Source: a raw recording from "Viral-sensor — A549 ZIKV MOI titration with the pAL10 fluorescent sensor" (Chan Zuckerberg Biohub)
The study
Live A549 human lung adenocarcinoma cells carrying the pAL10 fluorescent Zika-virus sensor were imaged in 3D over time on a Dragonfly confocal. The series has one uninfected control well and wells given Zika virus at MOI 0.2, 1 or 5, with 16 fields per condition.

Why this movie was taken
It is one of the MOI 1 fields (well 05), part of a viral-sensor timelapse collection and not chosen for what it shows. Left: pAL10 fluorescence (white). Right: label-free phase of the same field, one plane. From general knowledge, not the record, such sensors are anchored in the endoplasmic reticulum and move into the nucleus once cut by the viral protease. 100 frames, 30 min apart, 0 to 49.5 h after the first frame; time since infection is not recorded. 0.412 µm per pixel. Fluorescence is a projection that may not span the cells' depth, reduced in size, with gamma 0.7 and fixed contrast; the brightest parts can saturate. Bleaching, drift and focus are uncorrected. Fields of one well may overlap, so they are not independent replicates.

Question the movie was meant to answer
Does the sensor's brightness or location in the cells, or the cells' shape and number, change over time at MOI 1, and if so when and in which cells?

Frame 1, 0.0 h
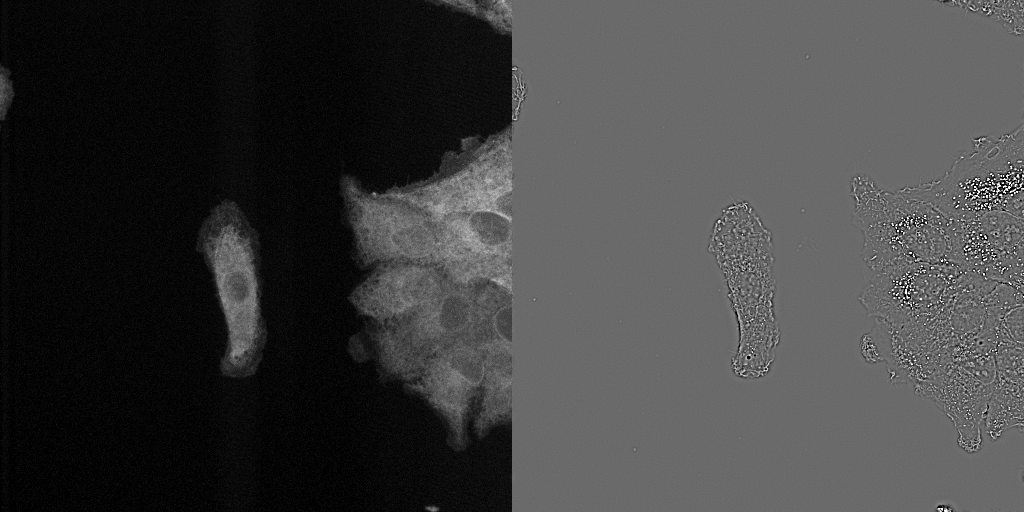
The A549 cells here carry a sensor whose position should report Zika protease activity. Zika translates its genome as one polyprotein on the endoplasmic reticulum (ER), where host proteases and the viral NS2B-NS3 protease cut it into working proteins. Sensors of this type are generally held on the ER and release a fluorescent fragment to the nucleus when NS2B-NS3 cuts them, so the experiment asks which cells make active protease, when, and what happens to them afterwards.

At this first time point pAL10 looks mostly uncut: it fills the cytoplasm in a fine mesh, as expected for ER, and most visible nuclei are darker than their surroundings. The thin margins of the lone elongated cell and the ruffled edge of the island carry little sensor, consistent with actin-rich lamellae that ER scarcely enters. One nucleus in the island's upper part contrasts only weakly with its cytoplasm, but ER above or below it in the projection could explain that, so it is not evidence of cleavage.

The cells are spread and attached, with open substrate to move into. Several island cells hold clustered refractile granules in phase, probably lipid droplets or lamellar-body-like vesicles. With infection time unknown, virus may already be inside without detectable protease activity.

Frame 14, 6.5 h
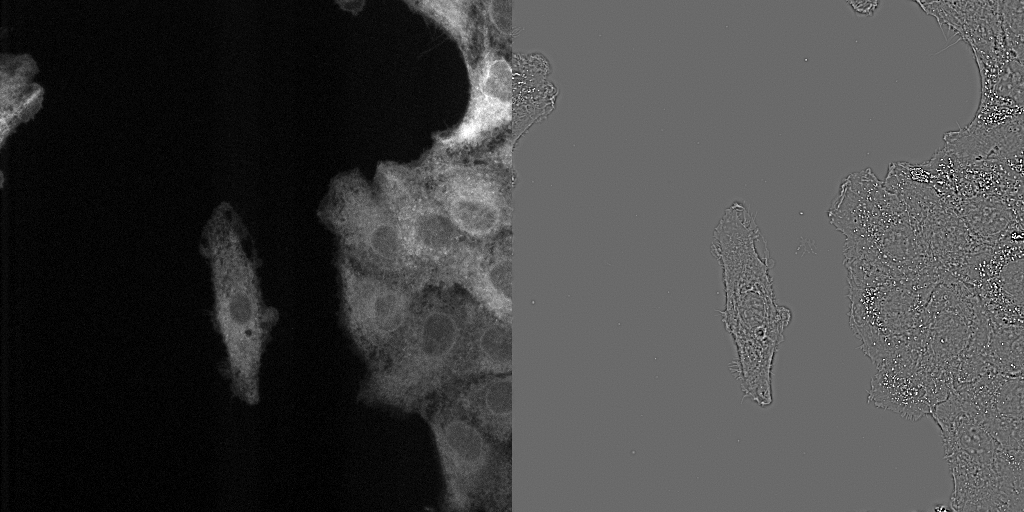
The epithelial island is mainly migrating and closing gaps, with no convincing sign yet of widespread Zika protease activity. Its edge cells push lamellae into open substrate. A strongly pAL10-positive cell from the group above reaches downward from about 2 h, touches the island by 4-4.5 h and builds a broad contact with it by 6.5 h, leaving a smooth concave margin that suggests actomyosin tension. That cell was bright when it entered, so higher expression or a thicker body probably explains its signal better than infection does.

In most cells pAL10 remains reticular, with darker nuclei outlined by bright rims, as expected because the nuclear envelope is continuous with the ER. The weakly contrasting nucleus noted at the start soon became clearly darker than its cytoplasm, which argues against cleavage there. One upper-island nucleus now has a bright rim and a pale interior, ambiguous in projection but worth following.

The lone cell narrows and carries a sensor-free vacuole, perhaps a macropinosome; its nucleus stays dark.

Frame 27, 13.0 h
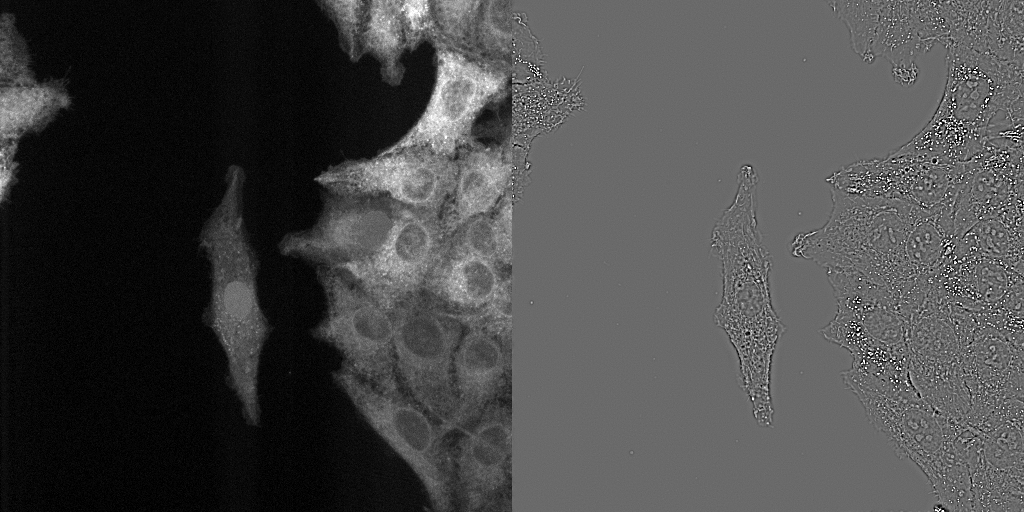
Two cells now show the first convincing sign of Zika protease activity. In the lone elongated cell, the nucleus stays darker than the cytoplasm through 11 h, nearly matches it around 12 h and is about 1.7 times brighter than the nearby cytoplasm by 13 h, while the cytoplasm loses contrast. The island's protruding edge cell lags behind: its nucleus brightens by roughly a quarter from 12 h, fills evenly and loses its rim, but is still about a fifth dimmer than the cytoplasm beside it. NS2B-NS3 has probably cut pAL10 from the ER, letting the fragment accumulate in the nucleus. Both cells remain spread, so mitotic envelope breakdown is an unlikely explanation, and neighbours keep dark, rimmed nuclei, which argues against a field-wide imaging change.

The other cells proliferate. An upper-island cell excludes sensor from an irregular core at 7 h, as expected around condensed chromosomes, and leaves two apparent daughters by 8 h. The pale-nucleus cell beside it does the same at 8.5 h, so that ambiguous nucleus preceded mitosis and was not cleavage. A lower-island cell rounds at 11 h and respreads, probably another division. Neither sensor-positive cell shows overt damage yet.

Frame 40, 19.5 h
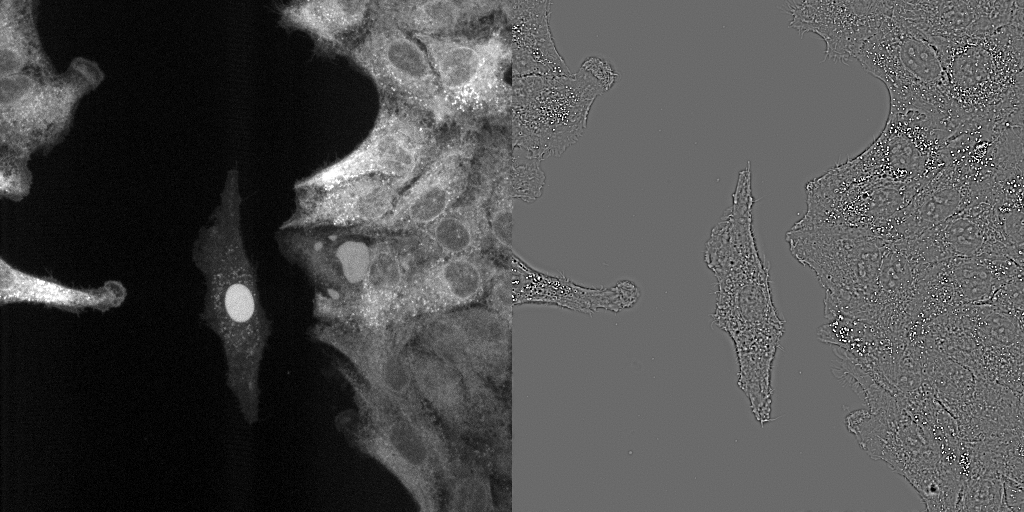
Cleavage of pAL10 is continuing in the same two cells and has not clearly spread. In the lone cell the nucleus brightens steadily, reaching about three times the nearby cytoplasm by 15 h, while the cytoplasm dims to a faint haze with scattered puncta. That opposite movement fits NS2B-NS3 cutting ER-held sensor faster than it is replaced, with the fragment trapped in the nucleus, better than a general rise in expression.

The edge cell is slower: its nucleus only matches the adjacent cytoplasm at 14-14.5 h, then exceeds it. There a smooth cytoplasmic mass, at first as bright as the nucleus, presses against it; the nucleus flattens and indents between about 16 and 18 h. The mass may be ER reorganized around viral replication vesicles, which cluster on one side of the nucleus in Zika-infected A549 cells [PMC13288479]. Compact sensor-rich bodies appear on both sides of the mass from 14.5 h and persist; they could be micronuclei importing the fragment, or aggregates.

Both cells stay attached, so protease activity precedes any visible death. A lower-island cell near the edge cell divides at 14-14.5 h, its two bodies separating around a gap. Neighbours touching the edge cell mostly keep dark, rimmed nuclei, so detectable cleavage has not passed to them.

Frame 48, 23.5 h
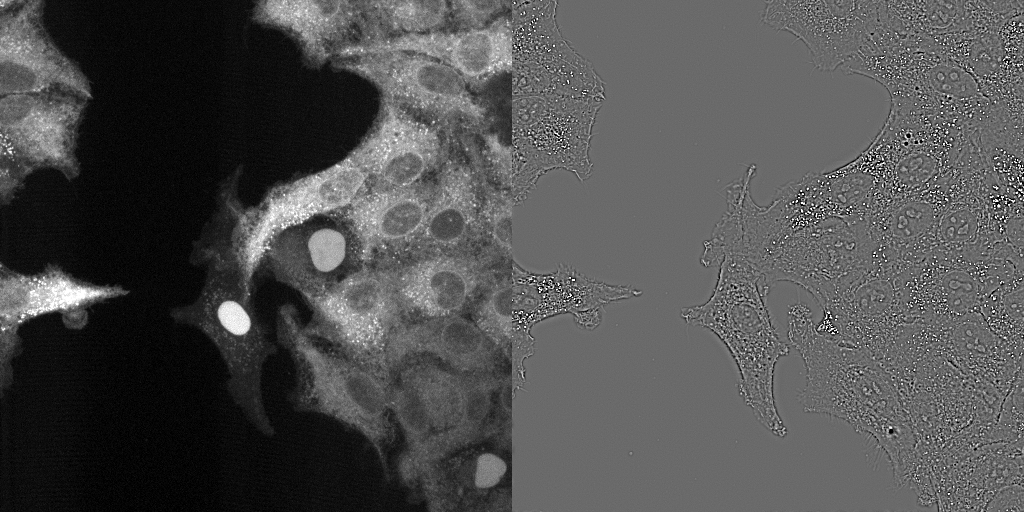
The two cells that have cut pAL10 remain motile and capable of cell contact, so protease activity has not yet disabled their adhesion or cytoskeleton. The edge cell reaches the lone cell with a thin bridge by about 21.5-22 h, and the bright, uncleaved cell above it crawls down to the same contact by 23.5 h. The lone cell stays spread with several protrusions, its fragment concentrated in the nucleus.

The edge cell's compact bodies fade at 20 h and are gone by 21 h, while its indented nucleus rounds up. They were probably transient aggregates or vesicles, though ruptured micronuclei would also lose fragment. The rounding suggests whatever deformed the nucleus has relaxed or moved, although smooth cytoplasm persists beside it.

A third cell with a filled, bright nucleus comes into view at the far end of the lower island, away from its free edge, from 20.5 h, already converted, so its cleavage time is unknown. Immediate neighbours, and the lower-island nuclei now legible, remain dark: no new conversion is visible within view.

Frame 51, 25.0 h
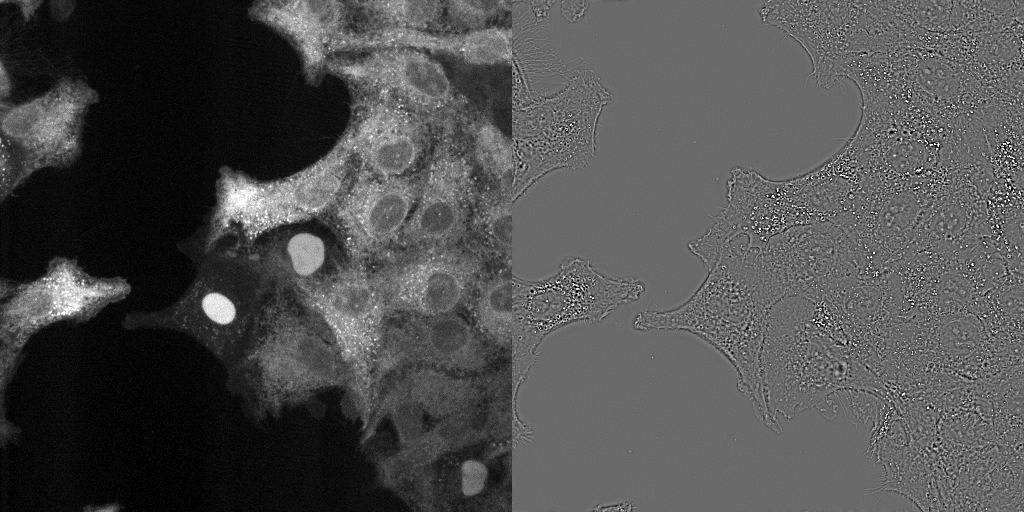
The cells that have cut pAL10 are being enclosed by the migrating epithelium, yet detectable cleavage does not pass to their new neighbours. The uncleaved cell just below the lone cell spreads against it by 24.5 h, and the gap between them and the edge cell is closed by 25 h. The bright uncleaved cell withdraws its downward process while growing a broad lamella into open substrate, which may be contact inhibition of locomotion. Its nucleus and those of the other touching cells remain rimmed or darker than cytoplasm, although newly acquired virus would need hours to produce enough protease.

The lone cell still extends a long protrusion toward the cell across the gap, so its actin machinery works. The third converted cell's nucleus becomes notched by 25 h, resembling the edge cell's earlier indentation; a perinuclear viral or ER mass could be pressing on it, but none is resolved. Faint oval bodies appear where lone and edge cells meet, perhaps vesicles or shed fragments. No converted cell visibly rounds or detaches.

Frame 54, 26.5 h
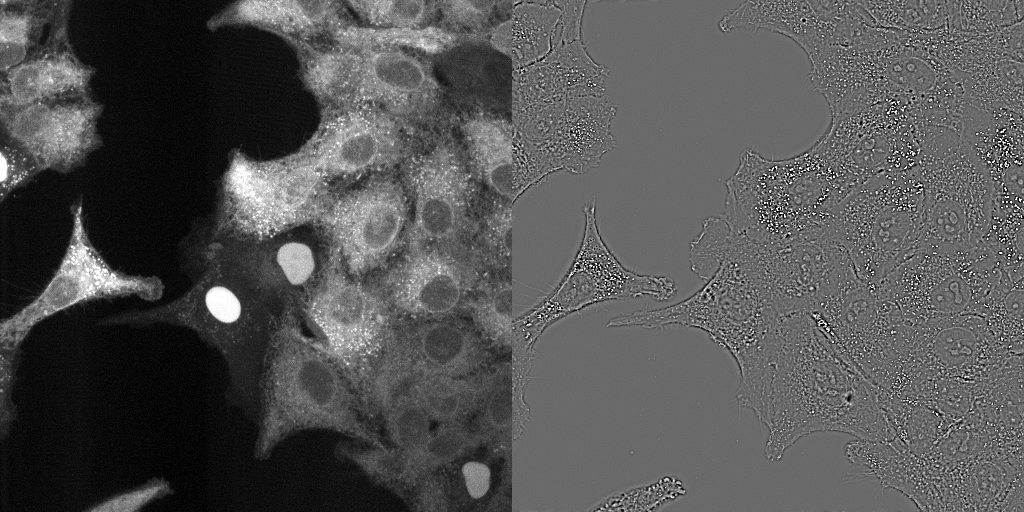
A fourth cell that has cut pAL10 is now coming into view in the group across the gap. At 25-25.5 h only its dim cytoplasm with bright puncta shows; by 26 h part of a very bright nucleus appears beside it. Its cytoplasm was already depleted, so it probably converted earlier out of view, and this is not a newly timed cleavage. The puncta resemble the lone cell's, perhaps sensor left in vesicles or ER remnants that the protease does not reach.

The uncleaved cell facing the lone cell explores actively. It sends thin processes toward it at 25.5 h, ruffles upward at 26 h, then holds two protrusions by 26.5 h. Its nucleus stays darker than its cytoplasm, so its strong signal still looks like expression and thickness rather than cleavage.

The uncleaved cell below the lone cell spreads into open substrate with a distinctly dark nucleus, despite about two hours of contact. The other converted cells remain attached, and the third cell's nuclear notch becomes shallower.

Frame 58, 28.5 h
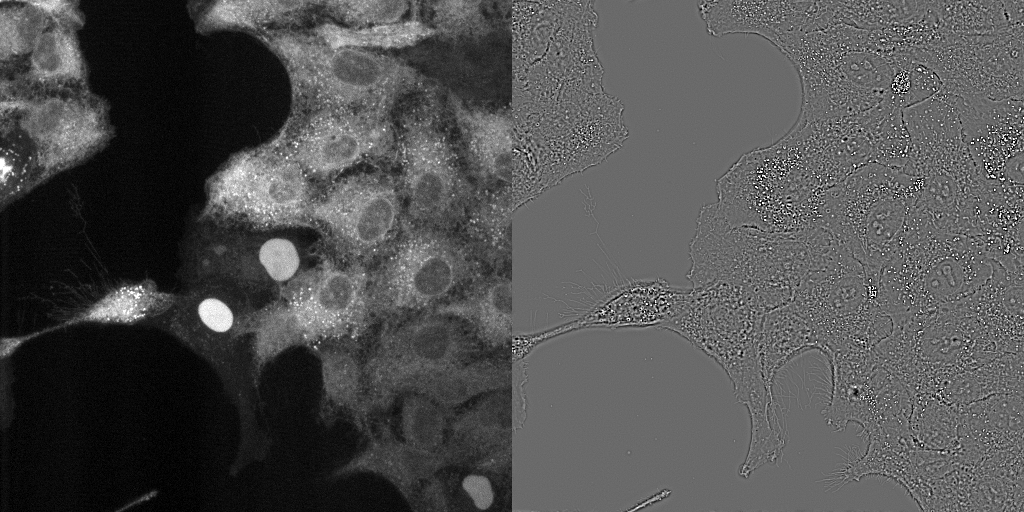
The uncleaved cell below the lone cell divides while touching a cell with active protease. Still spread with a dark nucleus at 27 h, it contracts by 27.5 h, excluding sensor from a small irregular core, probably condensed chromosomes, while retraction fibres hold its old footprint. By 28 h two lobes separate, and by 28.5 h the apparent daughters spread with a gap between them. Neither shows a bright, filled nucleus, though their nuclei are hard to resolve. Contact has therefore not blocked its cell cycle or visibly transferred infection.

The lone cell pushes a long, sensor-poor process down beside the dividing cell and withdraws its sideways one, so it still remodels actin. The bright uncleaved cell from across the gap reaches it at 27 h, overlaps it, then pulls in its upper process by 28.5 h, leaving branched membrane fibres. Its nucleus is dark through 28 h; its compact body hides it afterwards.

The fourth converted cell's bright signal becomes irregular, but the field edge cuts it off, so nuclear fragmentation cannot be claimed.

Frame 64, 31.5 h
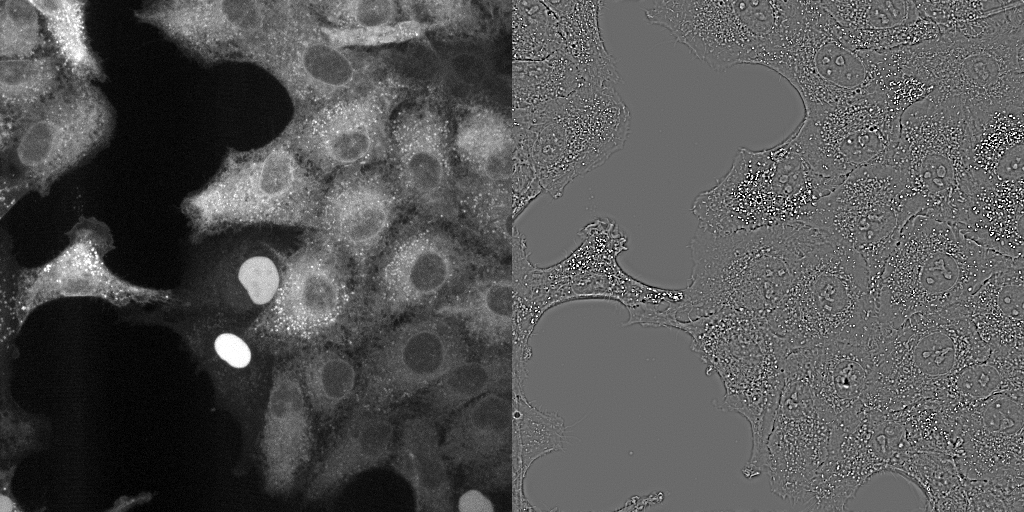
Zika protease activity remains confined to the already converted cells, and the division beside them has now produced two daughters without detectable cleavage. One daughter stretches along the lone cell's flank; the other spreads on the far side of a gap that closes by about 30.5 h. Both then show nuclei darker than cytoplasm, settling the earlier uncertainty. These cells may be uninfected, or infected with too little protease to detect.

The bright uncleaved cell contracts into a blebbing body by 29.5-30 h, leaving retraction fibres, then respreads with a ruffle and a trailing process by 31.5 h. It does not divide, and a dark nucleus reappears, so a burst of actomyosin contraction during detachment probably explains the rounding better than mitosis or death.

The lone cell's nucleus stays intensely filled, while its sensor-poor downward process narrows. The edge cell's faint oval bodies fade by about 30 h, and its nucleus is notched again by 31.5 h. The fourth converted cell leaves view, so its fate is unknown.

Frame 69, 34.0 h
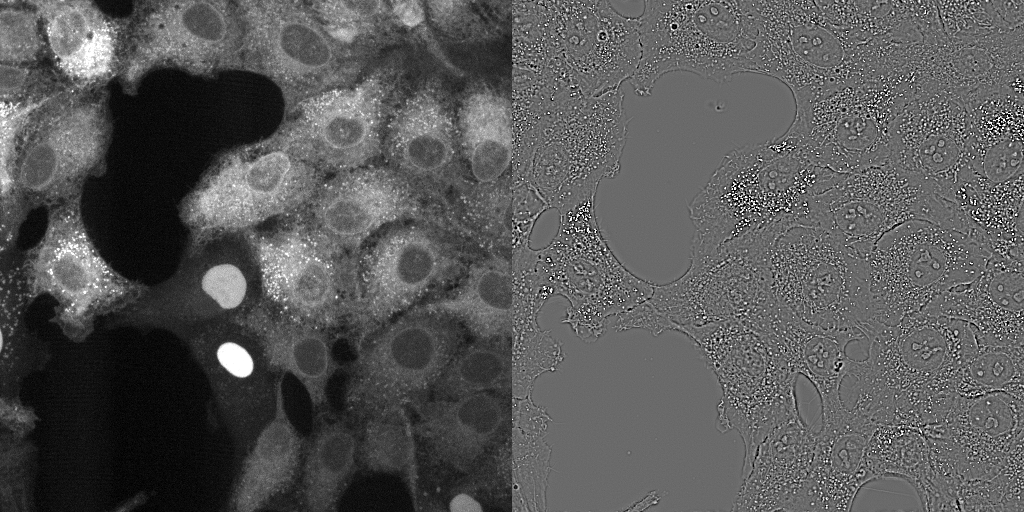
Zika protease activity stays confined to the converted cells while the uncleaved cells around them close the sheet. The bright uncleaved cell shifts its polarity: by 32 h its front swings up to the cell above, and its trailing process pulls off the edge cell, leaving branched retraction fibres. By 33 h it ruffles back along that route, and by 33.5-34 h it has rejoined the edge cell and spread. Its puncta gather above, then around, a nucleus that stays dark. They may be vesicles drawn toward the cell centre, and puncta alone do not show cleavage.

Another bright cell ruffles across the upper gap at 33 h and bridges it by 33.5 h. Its nucleus looks pale and rimmed at 34 h, which is ambiguous in projection.

The daughter beside the lone cell pulls back from 33 h, opening smooth-edged gaps but keeping a thin tether. The edge cell's nucleus loses its notch again, so that deformation is reversible. A bright sliver at the field edge, beside dim, punctate cytoplasm, may be the fourth converted cell returning.

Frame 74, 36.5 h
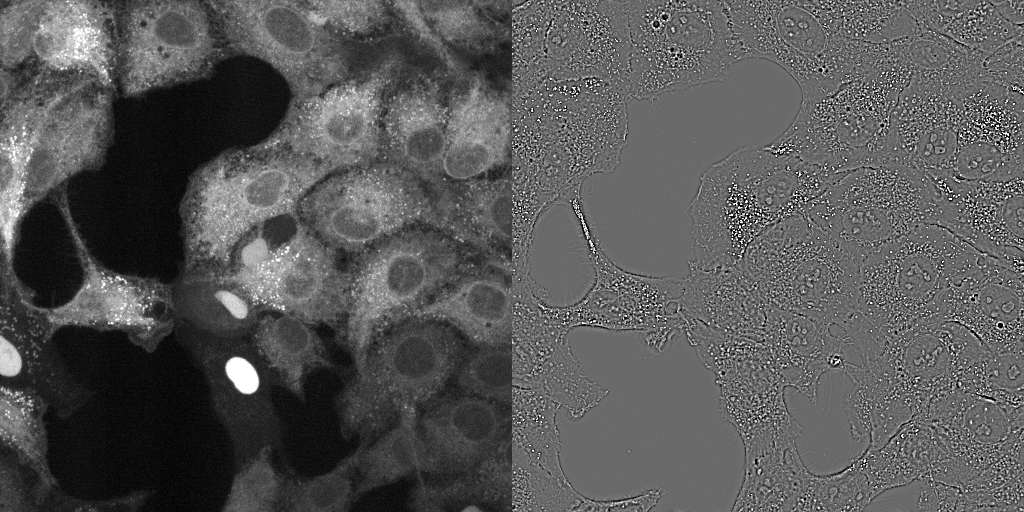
The edge cell, which had already cut pAL10, now appears to divide, so protease activity has not blocked its cell cycle. At 34.5 h its bright nucleus vanishes and signal spreads evenly through the contracting body, as expected if the envelope breaks down and releases a soluble fragment. The cell is round in phase at 35-35.5 h, with neighbours still attached. By 36 h two separate bodies contain regaining nuclear signal, and by 36.5 h both apparent daughters have compact, bright nuclei, one next to the punctate cell and one wedged among the upper neighbours. Rebuilt nuclei have probably re-imported the inherited fragment; this recovery argues against lysis or nuclear rupture in death.

The lone cell's nucleus stays filled throughout, so the loss was specific to the dividing cell. The punctate uncleaved cell stretches toward the nearer daughter and thins its upper process to a tether; its nucleus is hard to judge at 36.5 h. The sliver suspected to be the fourth converted cell now shows a bright nucleus beside dim, punctate cytoplasm. That fits the fourth cell but does not prove it, because the nucleus was out of view for about 4 h and reappeared roughly 75 µm away along the field edge.

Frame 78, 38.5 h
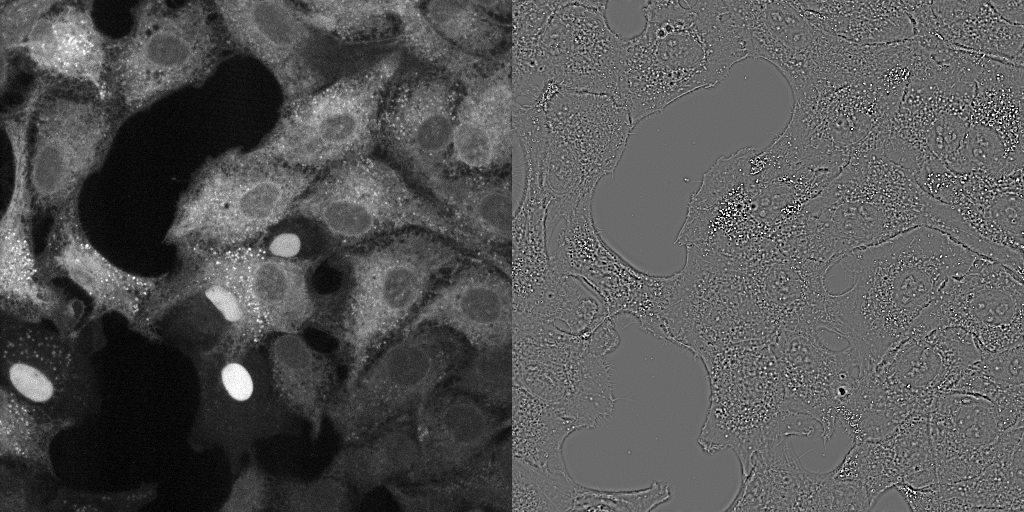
The edge cell's division has given two viable daughters, each still holding cleaved pAL10 in its nucleus. The upper daughter moves away from its sister among uncleaved neighbours, while its compact, irregular nucleus becomes a smooth oval by 37.5 h, as expected after envelope reassembly. The lower daughter's nucleus stays elongated and curved around a smooth, dim cytoplasmic mass. This resembles the parent's indentation, so a viral or ER compartment was probably inherited or rebuilt, although simple crowding could also bend the nucleus.

The converted cell at the field edge, probably the fourth one, moves fully into view with one intact oval nucleus and punctate, depleted cytoplasm. If it is the same cell, this argues against the fragmentation considered at 28.5 h; if not, it is a fifth converted cell.

The punctate uncleaved cell contracts between thin tethers at 37 h, then crawls up its upper one, broadening it into a lamella. By 38.5 h it bridges the sheet, its nucleus faintly rimmed and not filled. The uncleaved neighbour between the daughters keeps a darker nucleus, while small gaps open along its far side, probably from local tension.

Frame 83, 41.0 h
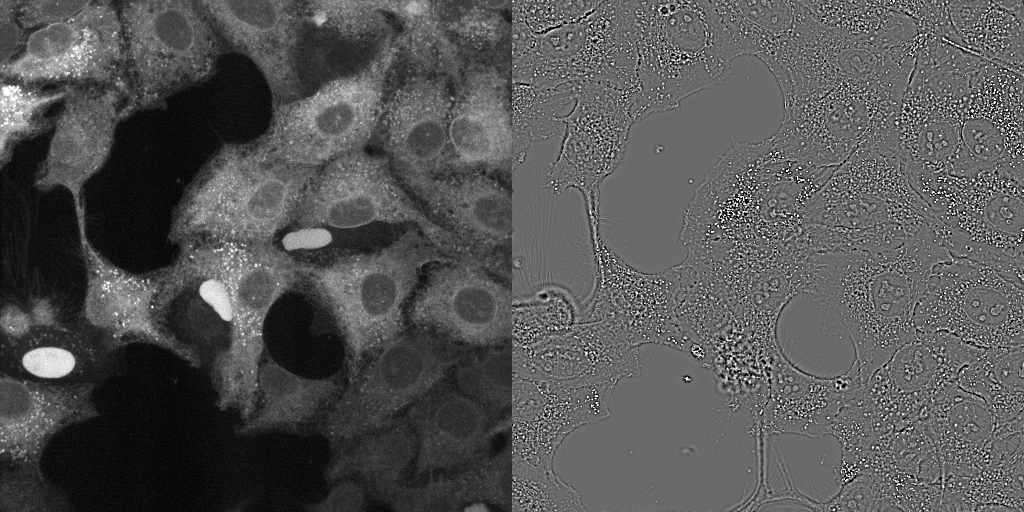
The lone cell now dies, about 27 h after its sensor cleavage became detectable. Intact through 39.5 h, it narrows by 40 h as its nucleus dims and its cytoplasm brightens, so cleaved pAL10 is probably escaping a leaky nuclear envelope. Mitosis could begin similarly, but by 40.5 h the cell collapses into a compact, intensely fluorescent body, and by 41 h that signal is lost while phase shows a granular, blebbed remnant above retraction fibres. An apoptosis-like collapse followed by plasma-membrane rupture fits; the exact pathway is unproven, as is Zika as the cause.

The uncleaved neighbour between the edge cell's daughters extends over the remnant, probably filling vacated space. Both daughters and the fourth converted cell keep filled nuclei, so death is not synchronous; the upper daughter elongates between neighbours.

Beside the fourth cell, a bright uncleaved cell with a dark nucleus at 40 h retracts, leaving fibres and a rounded phase body. Whether it rounded or moved off is unclear.

